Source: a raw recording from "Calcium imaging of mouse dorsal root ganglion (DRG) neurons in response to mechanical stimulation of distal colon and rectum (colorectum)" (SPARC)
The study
The authors image whole dorsal root ganglia (DRG), T12 to S1, ex vivo and still connected to the colorectum, to characterise how colorectal sensory neurons respond to mechanical and chemical stimuli and where those neurons lie.

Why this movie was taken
It is one of many recordings across ganglia, mice and stimuli, not chosen for what it shows and possibly uneventful. It shows the L2 DRG of a female mouse (18.5 weeks, zymosan group; treatment not described). VGLUT2 sensory neurons express GCaMP6f (brighter when calcium rises); widefield. Only a small share of a ganglion's neurons serve the colon. The stimulus, read from the file name, is fluid flow along the colorectal lining (mucosal shear); its onset is not recorded. "Lyr1" may mean a focal layer (unsure). Top: fluorescence, reduced in size. Bottom: the same field, aligned, each spot's rise over baseline relative to its surroundings (black none, white 4%), lightly smoothed. This hides field-wide changes; focus shifts, movement or debris can light it up, and rings or crescents during shifts are probably dust. 175 frames, 0 to 34.8 s, one kept in 12, so brief events can be missed. Scale not recorded; the record's frame rate does not fit this file.

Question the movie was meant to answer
Do any neurons in this ganglion change calcium during mucosal shear, and if so which and when?

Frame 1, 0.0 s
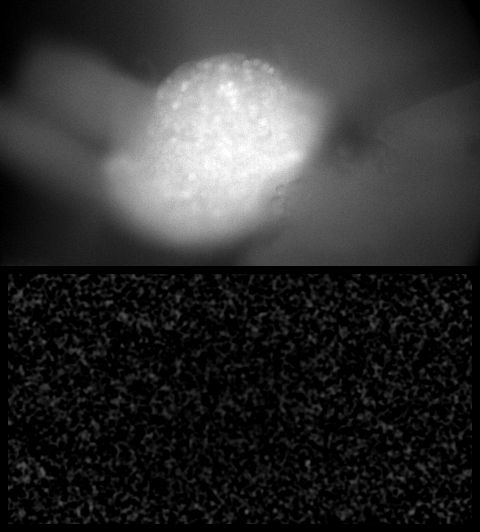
The L2 ganglion houses the cell bodies of sensory neurons, each sending one axon branch out to the body and another into the spinal cord. Their round somata pack the ganglion, resolved best along its upper margin and blurring into a common glow deeper down, while the dimmer bands leaving one end are probably nerve or root. In colonic afferents, flow over the mucosa would deform endings in the gut wall and open mechanically gated channels; if the endings reach threshold, spikes travel to the ganglion. Spikes that invade the soma open voltage-gated calcium channels, and GCaMP6f brightens within a fraction of a second, then fades more slowly as calcium is cleared. The soma thus reports distant firing without itself being touched. L2 lies at or just beyond the tail end of the thoracolumbar supply: tracing elsewhere puts the mouse colon's spinal afferents mainly in T10 to L1 and L6 to S1 [PMC6288476, PMC11263295]. Most neurons here therefore serve other targets, and at most a few should respond. Zymosan is used elsewhere to sensitise colonic afferents, but the treatment here is unknown.

For now no neuron stands out as active: the rise map holds only fine speckle, as strong outside the ganglion as within it. The brighter somata therefore probably differ in GCaMP6f level, resting calcium or depth rather than in firing. Whether shear has begun is unknown.

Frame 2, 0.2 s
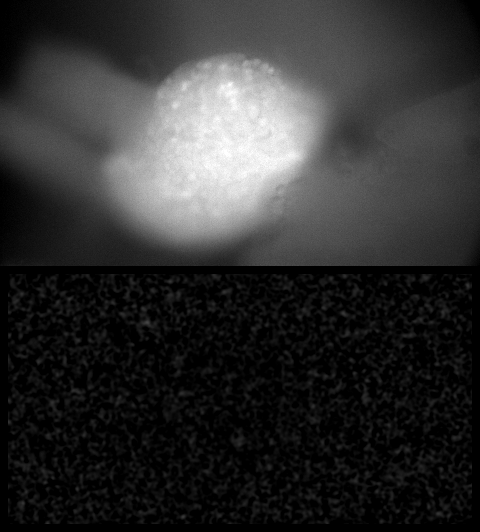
One neuron deep in the lower interior of the ganglion may be holding its calcium slightly above baseline. A faint patch there is only about 1% above its surroundings or less, but it is now the strongest local rise in the ganglion and a little above the flicker. It is still a single weak moment, and no soma visibly brightens with it. The other somata keep their pattern along the upper margin and in the interior, and the rest of the rise map is quieter than before.

Somatic GCaMP6f signals usually take longer than this interval to decay, so a strong burst elsewhere between the two frames would probably have left a glow. A lone spike, or firing in a neuron buried in the deep haze, could still go unseen. Apart from this candidate, the quiet fits colonic afferents at rest, before flow begins or with endings below threshold, but it equally fits a focal plane containing few colonic neurons.

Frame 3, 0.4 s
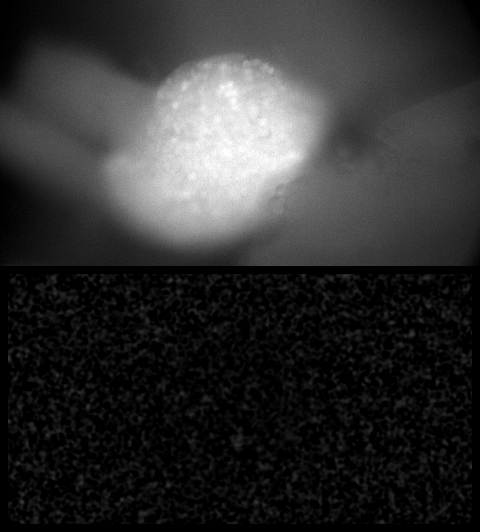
The candidate neuron in the lower interior of the ganglion still holds its calcium slightly above baseline at 0.4 s, while the other bright somata keep their pattern. Its faint patch reappears in the same place, whereas the speckle around it reshuffles, so chance flicker is becoming less likely.

If it is a neuron, its calcium is barely above baseline and steady rather than climbing. That could be the tail of earlier firing or weak ongoing discharge, with the soma's signal diluted by glow from cells above and below it. A slight focus shift over a bright soma could look the same. Only a steeper rise or a decay with GCaMP6f-like timing would separate these. With shear onset unknown, the patch cannot be tied to flow over the mucosa, and nothing suggests that a group of colonic afferents has been recruited.

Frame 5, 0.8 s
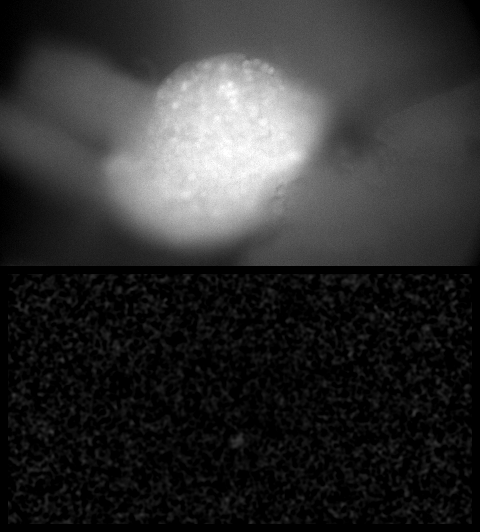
One neuron in the lower interior of the ganglion may be holding its calcium slightly above baseline, and perhaps raising it, while the others stay quiet. The faint patch has kept its place through 0.8 s as the speckle around it reshuffled, and it is now a little brighter and more compact. That makes chance noise unlikely, and my earlier "steady rather than climbing" may need softening, though the gain is close to the flicker.

The signal is still only about 1% or less, and no distinct soma brightens there in the fluorescence. If it is neuronal, low-rate firing would fit: each spike admits a little calcium before the last load is cleared, giving a slow build-up rather than the abrupt jump of a burst. Glow from overlying cells would shrink it further. A slow focus drift remains possible, although the other bright somata show no matching change. With shear onset unknown, this could equally be spontaneous firing in a non-colonic neuron.

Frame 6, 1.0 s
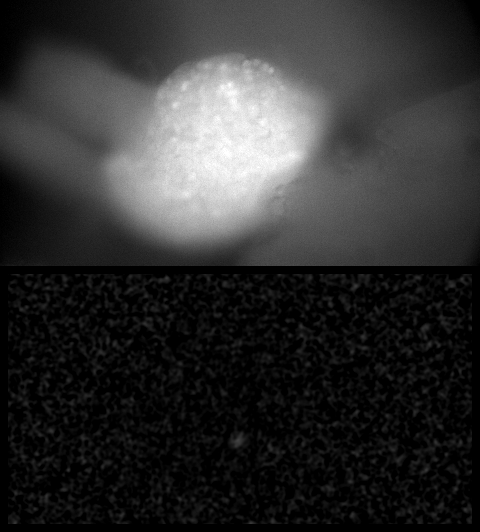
The candidate neuron in the lower interior of the ganglion is now raising its calcium further. Its patch has strengthened over the last 0.4 s, from roughly 0.6% to about 1.5% above its surroundings, and keeps its place while the speckle elsewhere reshuffles. No second neuron joins it.

A signal that climbs argues against my earlier idea of a tail from past firing, since calcium clearance should by now have begun to dim it. One or more new spikes, adding calcium before the last load is removed, would fit better. The ganglion has hardly moved over this second, which makes a focus or position change a less likely cause. The patch is broader and softer-edged than the somata resolved along the upper margin, and no outlined soma brightens with it, so the light probably comes from a cell out of the focal plane, blurred and diluted on its way up. Nothing yet ties it to shear.

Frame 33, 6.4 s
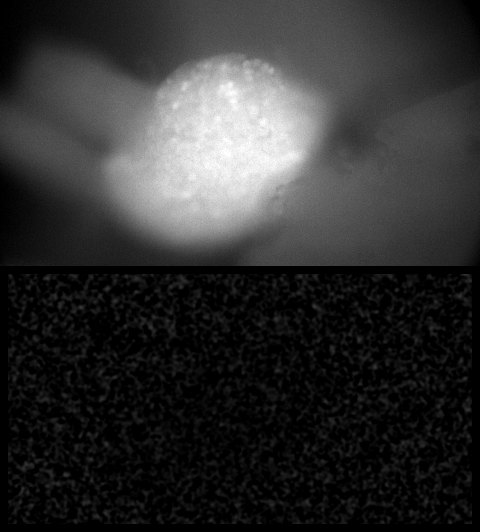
The candidate neuron in the lower interior of the ganglion clears its calcium and falls silent. From its high point at 1.0 s the signal halves by about 1.6 s, shrinks smoothly, and is lost in the flicker by about 2.8 s. A fast start to the fall with a slower tail, over one to two seconds, is what GCaMP6f shows in sensory somata after spikes, while pumps, exchangers and internal stores remove the load; in a related colorectal preparation it returns to baseline within 1 to 2 s [PMC6513768].

This shape favours a brief, weak episode of firing over sustained low-rate discharge. It also favours calcium over movement, because the ganglion kept its position and sharpness throughout the fall; its slight shift at about 4 to 5 s came only afterwards. No other neuron has taken its place. With shear onset unknown, the episode may be spontaneous, and the ganglion may now be at rest before flow, or flow may be recruiting no neuron visible in this plane.

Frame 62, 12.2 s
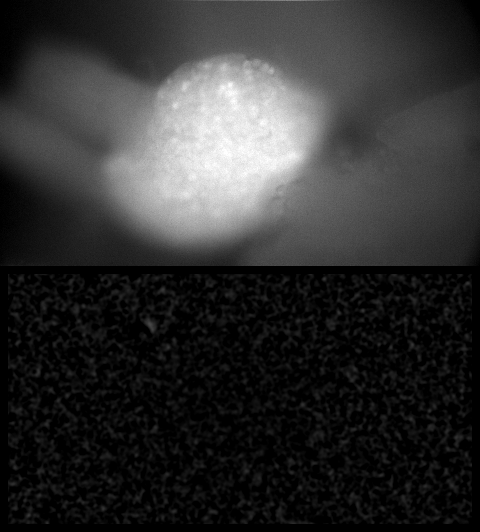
The neuron in the lower interior of the ganglion fires again. Its patch returns at the same site from 8.6 to 9.4 s, about 1% above its surroundings, and has faded by 9.8 s, leaving the cell at baseline through 12.2 s. The return to one site, with the ganglion almost still, makes a chance or movement artefact unlikely. The patch is again broad and dim, as a soma out of the focal plane would be. Two weak episodes about 8 s apart suggest intermittent firing, with calcium cleared in between, rather than steady discharge driven by constant flow. No other VGLUT2 neuron joins it, so if shear has begun it has not recruited a group of afferents in this plane.

The cleft beside the upper nerve or root band, where no somata are resolved, also flickers. Its spot was faintly present at 11.4 s, gone from 11.6 to 12.0 s, then back, and it has come and gone repeatedly before. A soma's GCaMP6f signal would fade more gradually, so rhythmic tissue movement or a dust edge is likelier than firing there.

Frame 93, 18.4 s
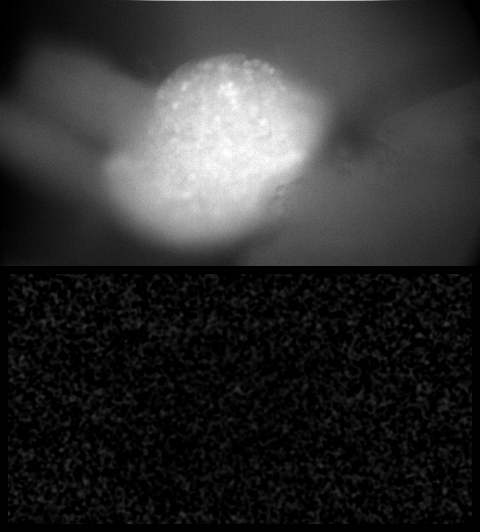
The ganglion's neurons stay quiet from 12.2 to 18.4 s, with no clear calcium rise in any soma. The cells along the upper margin and in the interior keep their pattern, and the neuron in the lower interior, active at about 9 s, has not produced another clear episode. Silence of this length after two short episodes suits occasional discharge better than a cell driven steadily by flow.

The cleft beside the upper nerve or root band is the only busy site. Its feature forms a clear ring at 12.8 and 13.8 s, returns partly ring-shaped at 17.8 and 18.0 s, slightly farther from the ganglion, and vanishes by 18.2 s. It comes back about once a second. A soma stays put, keeps a filled outline and loses its calcium signal more slowly, so this supports my reading of dust or rhythmic tissue movement.

The silence could mean that shear has not begun, that it leaves mucosal endings below threshold, or that responding colonic afferents lie outside this plane or in other ganglia. Nothing here separates these.

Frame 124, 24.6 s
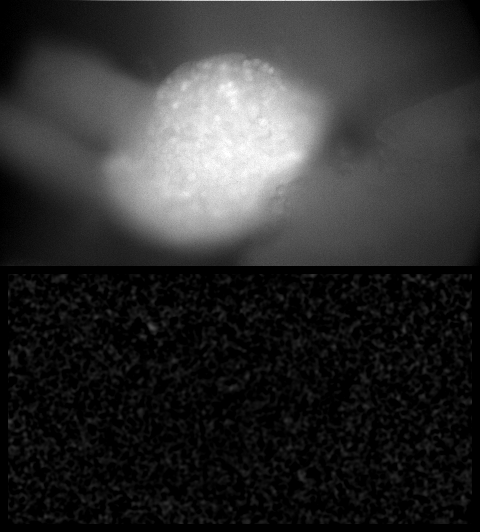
One neuron near the ganglion's far margin, at the end away from the nerve or root bands, fires a clear burst. Its calcium starts up at about 20.6 to 20.8 s, climbs for nearly a second to just over 4% above its surroundings, holds there until about 22.6 s, then falls by half by about 23.3 s and to a trace by 24.6 s. The signal is compact, about the size of a soma, and stays at one site. A single spike brightens a sensory soma faster, within about 0.2 s elsewhere [PMC5898788], and would not sustain a plateau, so a train of spikes probably kept calcium entry in step with clearance for over a second. Once it stopped, pumps and stores brought calcium down with a time constant of roughly 1.2 s.

The ganglion moved only slightly during the climb and plateau, so movement cannot explain the rise. The neuron in the lower interior stays silent, as does every other visible soma, while the cleft feature keeps flickering in its own rhythm. One cell firing alone could be a colonic afferent answering flow, or spontaneous discharge in a neuron with another target. Without shear timing these cannot be separated.

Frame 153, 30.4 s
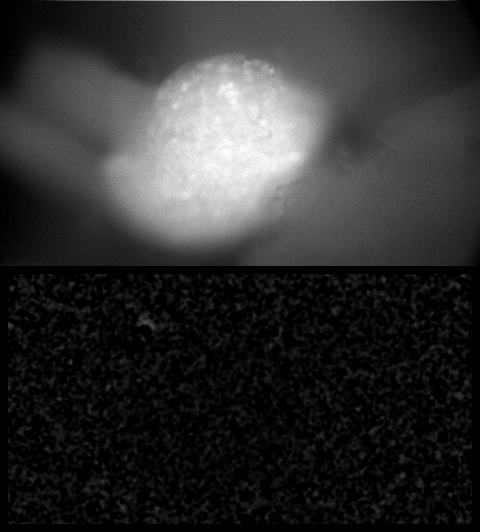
A second neuron, near the middle of the ganglion, fires a weak episode. Its calcium lifts from about 27.4 s, is highest at 28.6 to 28.8 s at roughly 1.5 to 2% above its surroundings, dips and partly recovers at 29.6 to 29.8 s, and is gone by about 30.4 s. A slow climb, two peaks and a fall over about a second suggest a few spikes in two loose groups. The spot is narrower than most resolved somata, which would suit a small neuron, and it lies about two soma widths from the lower-interior cell, so it is not that candidate.

The far-margin neuron meanwhile sheds its last calcium slowly: a trace of about 0.5 to 1% lingers to about 27.2 s, so its firing may have dwindled rather than stopped at once. The whole ganglion slipped by less than a tenth of a soma's width at 27.2 s, which could have distorted the end of that trace and the start of the mid-ganglion rise. It cannot explain a signal that peaks more than a second later and fades while the tissue is still. The same mid-ganglion spot also brightens in another recording of this ganglion, as a real cell would.

The cleft feature, now a crescent around a dark core, still looks like dust or movement. The VGLUT2 somata show no coordinated recruitment that would point to shear.

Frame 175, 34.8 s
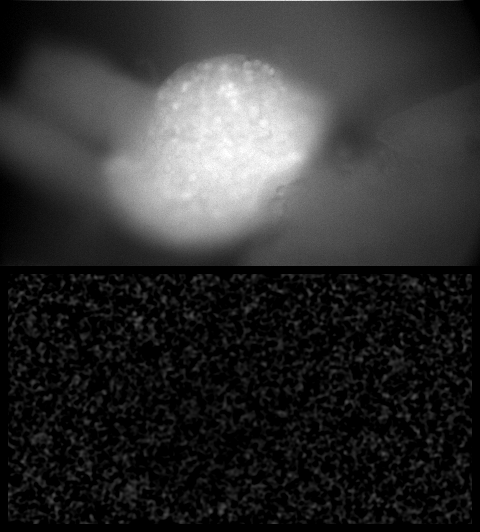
A spot in the upper interior of the ganglion, among the resolved somata, brightens late in this interval, but whether a neuron fired is unclear. It keeps one site from 33.8 to 34.6 s and is clearest at 34.4 s, at about 1% above its surroundings, which is more than flicker. A few spikes in one soma could do this. However, the site had been faintly raised ever since the ganglion slipped at about 27 s, and it lifts gradually rather than abruptly, so a bright soma edge slowly shifting against its surroundings could look the same. The speckle is stronger across the whole field at 34.8 s, so the loss there cannot be read as calcium clearance.

The mid-ganglion, far-margin and lower-interior neurons are all back at baseline. The cleft feature beside the upper band again changes between patch and curved streak, as moving dust or tissue would.

The recording therefore ends with three neurons having been active one after another, the far-margin cell most strongly, and with no group response. Silent colonic afferents may be below threshold, too deep to see, or absent from this plane; without shear timing, the frames cannot tell whether flow drove any of the cells.

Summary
The L2 ganglion houses somata of VGLUT2 sensory neurons, whose GCaMP6f brightens when spikes from distant endings reach the soma and admit calcium. Most somata stayed at baseline, as expected in a ganglion at or beyond the edge of the colon's thoracolumbar supply.

Three neurons were active, one after another. A lower-interior cell held a weak rise from the start, highest at 1.0 s and gone by about 2.8 s, and fired weakly again from 8.6 to 9.4 s. A far-margin cell gave the clearest event: calcium rose from about 20.6 s to just over 4% above its surroundings, stayed high until about 22.6 s, and was mostly gone by 24.6 s, with a trace to about 27 s. This suggests a spike train lasting over a second, then clearance. A mid-ganglion cell rose from about 27.4 s, was highest near 28.8 s and was silent by 30.4 s.

All three sites also light up in other recordings of this ganglion, so they are very probably neurons. A late upper-interior spot (33.8 to 34.6 s) appears in none of the four other recordings examined and remains uncertain. The cleft feature was probably dust or rhythmic tissue movement.

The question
Partly. Neurons did change calcium: the lower-interior cell (0 to 2.8 s and 8.6 to 9.4 s), the far-margin cell (20.6 to about 24.6 s) and the mid-ganglion cell (27.4 to 30.4 s).

Whether shear caused any of it is not shown, and the pattern argues mildly against it. The cells fired at scattered times, whereas in an L6 ganglion recorded during shear (a saline-group mouse) nearly all responding sites peak within a few seconds of each other. The same L2 cells are also active in recordings labelled as distension. Flow onset is unrecorded and times are nominal. A slow response shared across the ganglion would be hidden in the rise map, but the ganglion's overall fluorescence only drifted down by about 1%.

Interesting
1. The far-margin neuron fired during two shear recordings and, strongly, during one probable distension recording. Elsewhere, afferents that answer both distension and mucosal contact are found in the mouse pelvic, not splanchnic, supply [PMC6288476]. This cell may therefore fire spontaneously or serve another organ. I am confident of the calcium event, not of its cause. Time-stamped shear with no-flow controls, plus retrograde labelling from the colon, would decide.

2. The lower-interior neuron is active in all five L2 recordings examined, at irregular times. Its signal is broad and dim in both "Lyr1" recordings and more compact in the "Lyr2" ones, which suggests that its soma lies nearer the second focal plane. Confidence in a real, intermittently active neuron is fairly high; ongoing discharge is a guess. Recording without stimulation, and blocking spikes with a sodium-channel blocker (some sensory neurons resist tetrodotoxin), would test it.

3. The three neurons did not fire together, which hints at independent activity rather than a shared drive. Three cells in one plane are few, so confidence is moderate to low. Comparing event rates with and without flow, and between zymosan and saline ganglia, would show whether this is background firing and whether treatment raises it.

